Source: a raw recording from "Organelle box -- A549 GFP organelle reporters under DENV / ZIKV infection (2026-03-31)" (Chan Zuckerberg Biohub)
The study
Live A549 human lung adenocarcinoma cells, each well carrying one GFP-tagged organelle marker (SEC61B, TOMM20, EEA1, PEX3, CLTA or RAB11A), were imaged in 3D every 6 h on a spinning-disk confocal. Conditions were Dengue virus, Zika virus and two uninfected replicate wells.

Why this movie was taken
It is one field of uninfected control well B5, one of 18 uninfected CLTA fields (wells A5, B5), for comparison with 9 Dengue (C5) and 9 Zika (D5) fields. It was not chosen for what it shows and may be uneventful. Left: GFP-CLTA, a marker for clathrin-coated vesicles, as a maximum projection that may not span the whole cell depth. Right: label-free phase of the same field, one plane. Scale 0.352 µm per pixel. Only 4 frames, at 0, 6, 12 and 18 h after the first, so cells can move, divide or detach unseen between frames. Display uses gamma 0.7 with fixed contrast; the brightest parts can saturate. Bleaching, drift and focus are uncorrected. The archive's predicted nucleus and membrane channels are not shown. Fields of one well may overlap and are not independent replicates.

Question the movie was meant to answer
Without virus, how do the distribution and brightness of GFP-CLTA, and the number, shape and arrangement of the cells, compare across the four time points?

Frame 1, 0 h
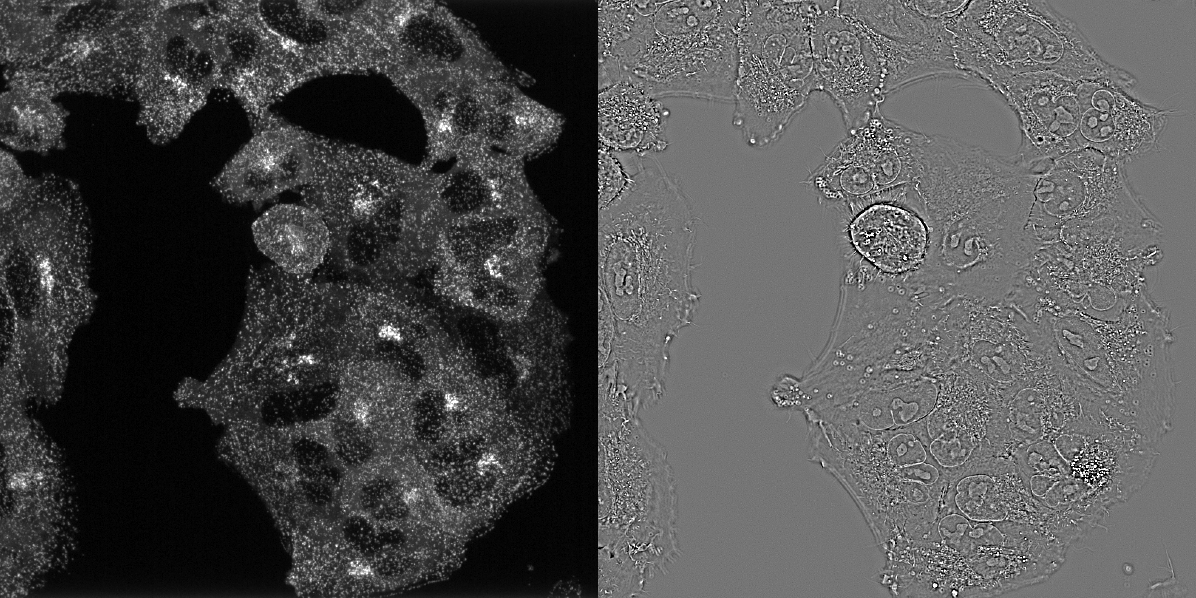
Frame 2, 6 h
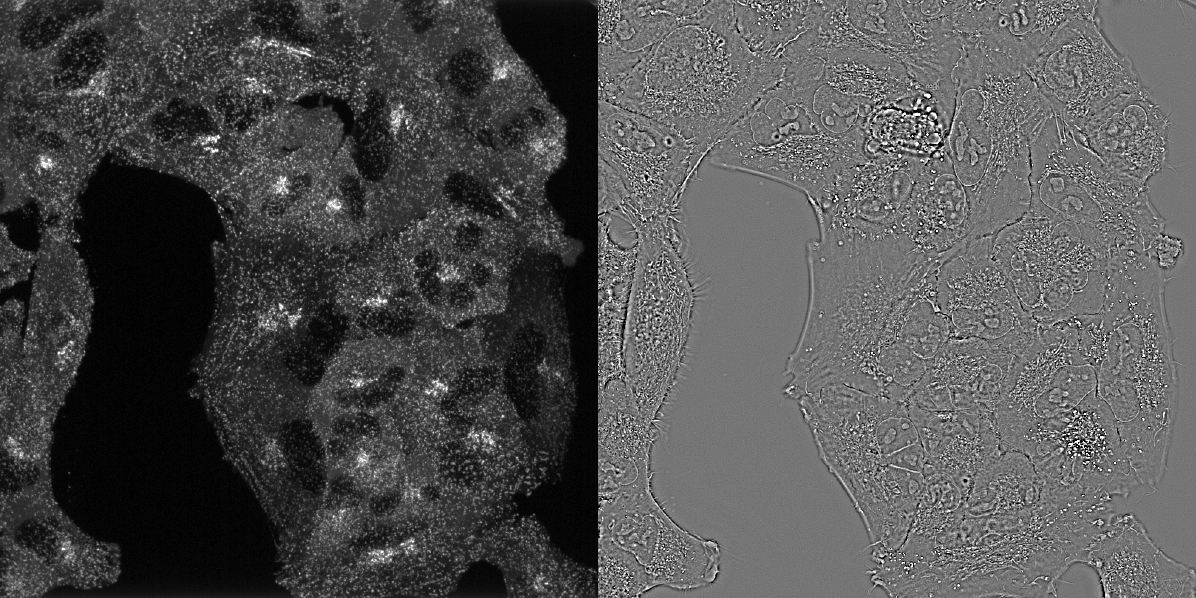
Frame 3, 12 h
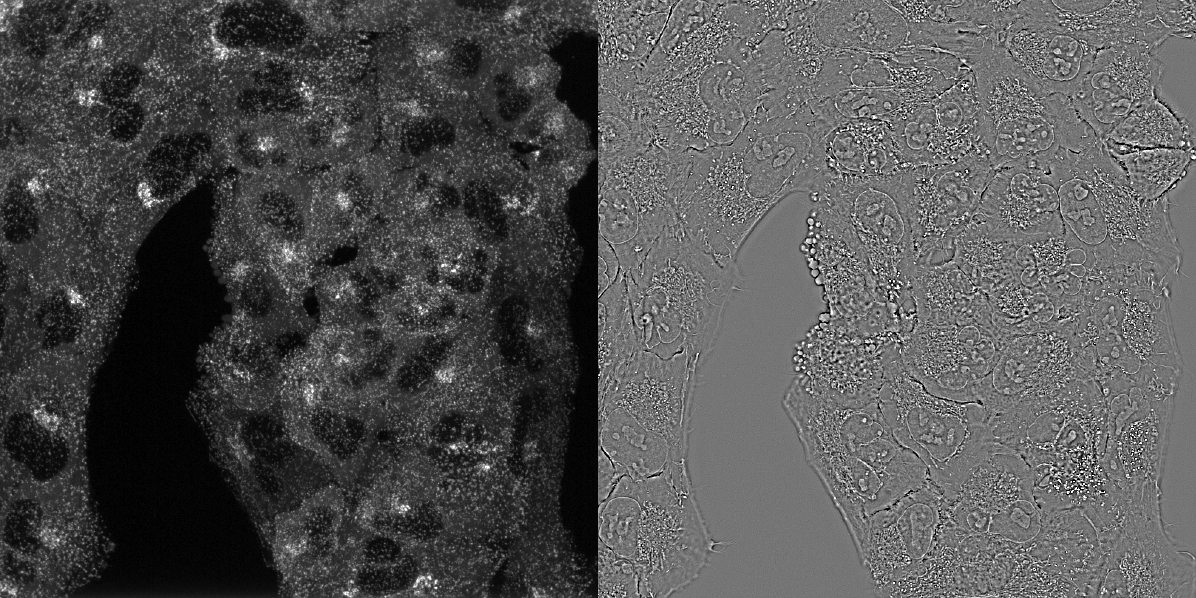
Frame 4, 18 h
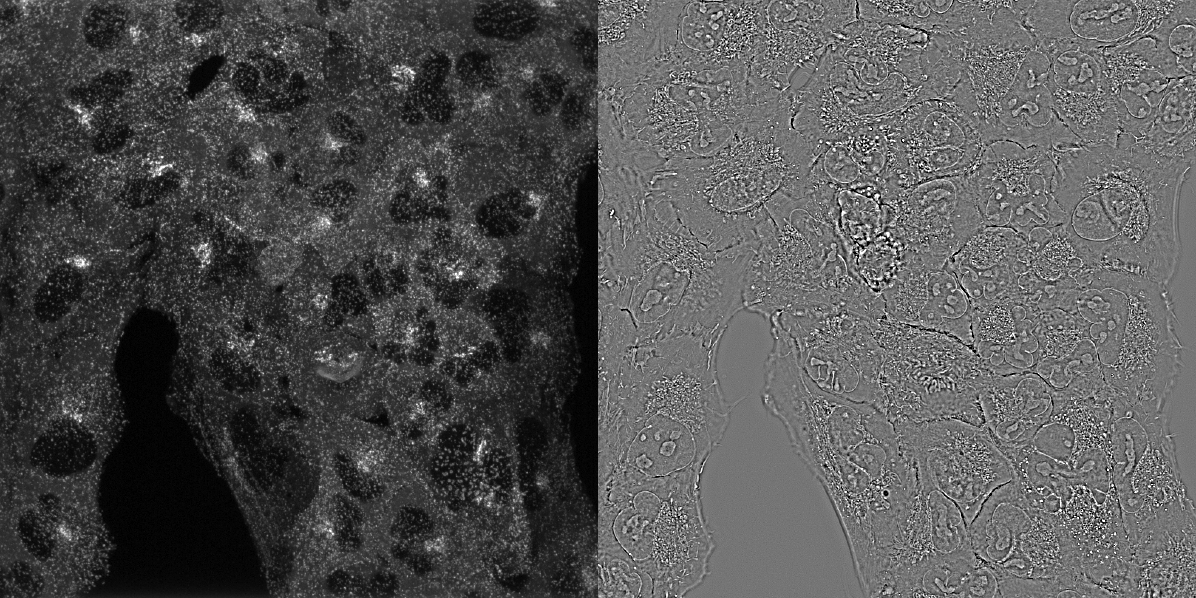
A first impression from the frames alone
Smooth GFP-CLTA crescent with bright puncta on its concave side, in a cell with no clear nuclear outline. Seen: one cell carries a smooth, continuous arc of GFP-CLTA, unlike the punctate clusters elsewhere. Bright puncta lie along its concave side, and phase shows short rods or folds there with no ordinary nuclear outline. Known: clathrin binds mitotic spindles and stabilises kinetochore fibres. Inference: spindle clathrin in a cell that stays flat in mitosis is the leading reading, but one-sided curvature and retained bright puncta are not typical of a bipolar spindle. A monopolar or tilted spindle, an actin-rich membrane cup, a cell-in-cell rim, or a fold in projection are real alternatives. It appears in one frame only.

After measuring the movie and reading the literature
Clathrin lines a dividing cell's chromosome crescent
In one uninfected lung-cancer cell that appears to be early in division, the vesicle-coat protein clathrin forms a smooth curved band along the inner side of a fan of chromosome-like rods, probably because it sits on spindle fibres, although the fibres themselves were not imaged.

The decisive tests, a tubulin label, a DNA channel and the z-stack, are not in these files. What follows concerns one cell: one crescent in 24 frames of six movies, and none in the five others opened.

At 18 h a flat cell in the uninfected sheet shows no nuclear outline. In phase, short rods and loops that look like condensed chromosomes fan outward in a crescent, towards a clear zone without organelles. Their inner parts overlap or meet a smooth band of GFP-CLTA. Neighbouring nuclei line up between panels by eye, but numerical registration is weak.

The band is real. It is more than twice as bright as the cytoplasm just outside it in all three sectors measured, and smoother than all 1,322 random arcs tested in the frame; one pixel in the crop is saturated. Some random arcs had a higher brightness ratio, and the arc was chosen by eye, so these numbers describe it and are not a significance test.

The best explanation, about 85% likely, is ordinary cell biology: a prometaphase spindle carrying clathrin. Clathrin with TACC3 and ch-TOG binds kinetochore fibres, and GFP-tagged light chain A is known on spindles. The convex chromosome arrangement resembles the known prometaphase rosette, which answers the first reader's worry about one-sided curvature: the chromosomes are one-sided too. That the band is microtubules, and that the concave-side puncta are vesicles near a pole, is inference.

Some evidence pulls the other way. The band stops short of the puncta. Spindle-like GFP is seen in 2 of 3 rounded cells, not clearly in the third. A cut-off Dengue-field cell has a smooth patch near chromosome-like rods, but over and to one side of them, not as a crescent. Of 16 smooth patches viewed, 13 were not beside such rods, so smoothness alone is not diagnostic and soluble GFP remains possible. One paper places heavy chain at spindle poles only from metaphase.

Other rivals are weaker. No phase boundary matches a cell-in-cell rim or fold. Perinuclear actomyosin forms on the cytoplasmic side of the envelope, not on the chromosomes' concave side. Anaphase needs a sister set that is not seen. The maximum projection can overlay depths and distort spacing against the single phase plane, but is unlikely to create the curve.

The nearest paper opened is PMC7875487, live CLTA-GFP on HeLa spindles. What remains new is a picture, not a mechanism. The z-stack and predicted nucleus channel would be the next check.

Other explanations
1. Within the spindle reading: monopolar, tilted, or early spindle with both poles on one side cannot be separated. No opposing chromosome set favours monopolar or poles together; two puncta clusters leave bipolar open. True monopolar about 30%.
2. Within the spindle reading: anaphase half-spindle. Trailing arms would fit, but no sister set is seen in the one phase plane. About 7%.
3. Soluble GFP pooling where organelles are excluded. For: similar smooth patches occur in interphase cells. Against: the 2-4-fold edge runs along the chromosomes, and the clear zone beyond the rods is dim, not bright. About 8%.
4. Perinuclear actomyosin (PANEM) or envelope remnant: PANEM forms on the cytoplasmic side of the envelope, whereas this band is on the chromosomes' concave side; clathrin is not an expected label. About 3%.
5. Cell-in-cell rim, membrane cup or fold: no phase boundary follows the arc, but one phase plane could miss it. About 3%.
6. Projection, display, saturation or focus: 1 saturated pixel and sharp puncta around the arc. A maximum projection can overlay different depths, so the spacing of band, puncta and rods may be wrong; it would hardly invent a smooth curve matching the phase rods. About 1% for the whole feature.

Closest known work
NEAREST: PMC7875487 (passages opened): endogenous CLTA-FKBP-GFP in HeLa, on the spindle and in the cytoplasm in mitosis, imaged live. Same protein and tag type; metaphase cells, another line. What is left as new: only the picture, a one-sided prometaphase crescent beside label-free chromosomes in a flat A549 cell, n=1.

PMC13400153 (passages opened): review; clathrin on kinetochore-fibre microtubules, including GFP-tagged chains; figure caption describes a fixed HeLa cell.

PMC2994903 (passages opened): transient CLTA-GFP at the spindle with DAPI chromosomes; other cells.

PMC4489650 (passages opened): model in which TACC3 recruits clathrin to kinetochore microtubules as they become established. Fits; no such image read.

PMC3702553 (passages opened): says heavy chain is not enriched at spindle poles until metaphase. Partly in tension with a prometaphase band, though the band is away from the puncta.

PMC5832872 (passages opened): prometaphase rosette, convex chromosome arrangement. Same geometry; clathrin not mentioned in the passages read.

PMC13258745 (passages opened): PANEM rival.

Not opened: PMC5778756, flat human mitotic cells (abstract). PMC2518958: only the header returned; abstract says clathrin is spindle-associated.

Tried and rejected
A first oriented-band detector returned interphase Golgi-like clusters, missed the arc and covered only 8 of 24 frames; not used as evidence. A second detector, with its thresholds set after the arc was known, found the arc as its 2nd and 3rd largest patches, so it was not independent of the arc; its largest was the cut-off Dengue-field cell, but 13 of the 16 patches viewed were not beside chromosome-like rods. Two sheet-edge registrations failed; the nuclear-interior one was flat but near zero shift. At the same position at 12 h there are ordinary interphase cells, but identity across 6 h is unknown. No systematic phase-first search for all mitotic cells was made, so the fraction of mitotic cells with spindle GFP is unknown. Searches found no matching picture of clathrin in monopolar or prometaphase spindles.

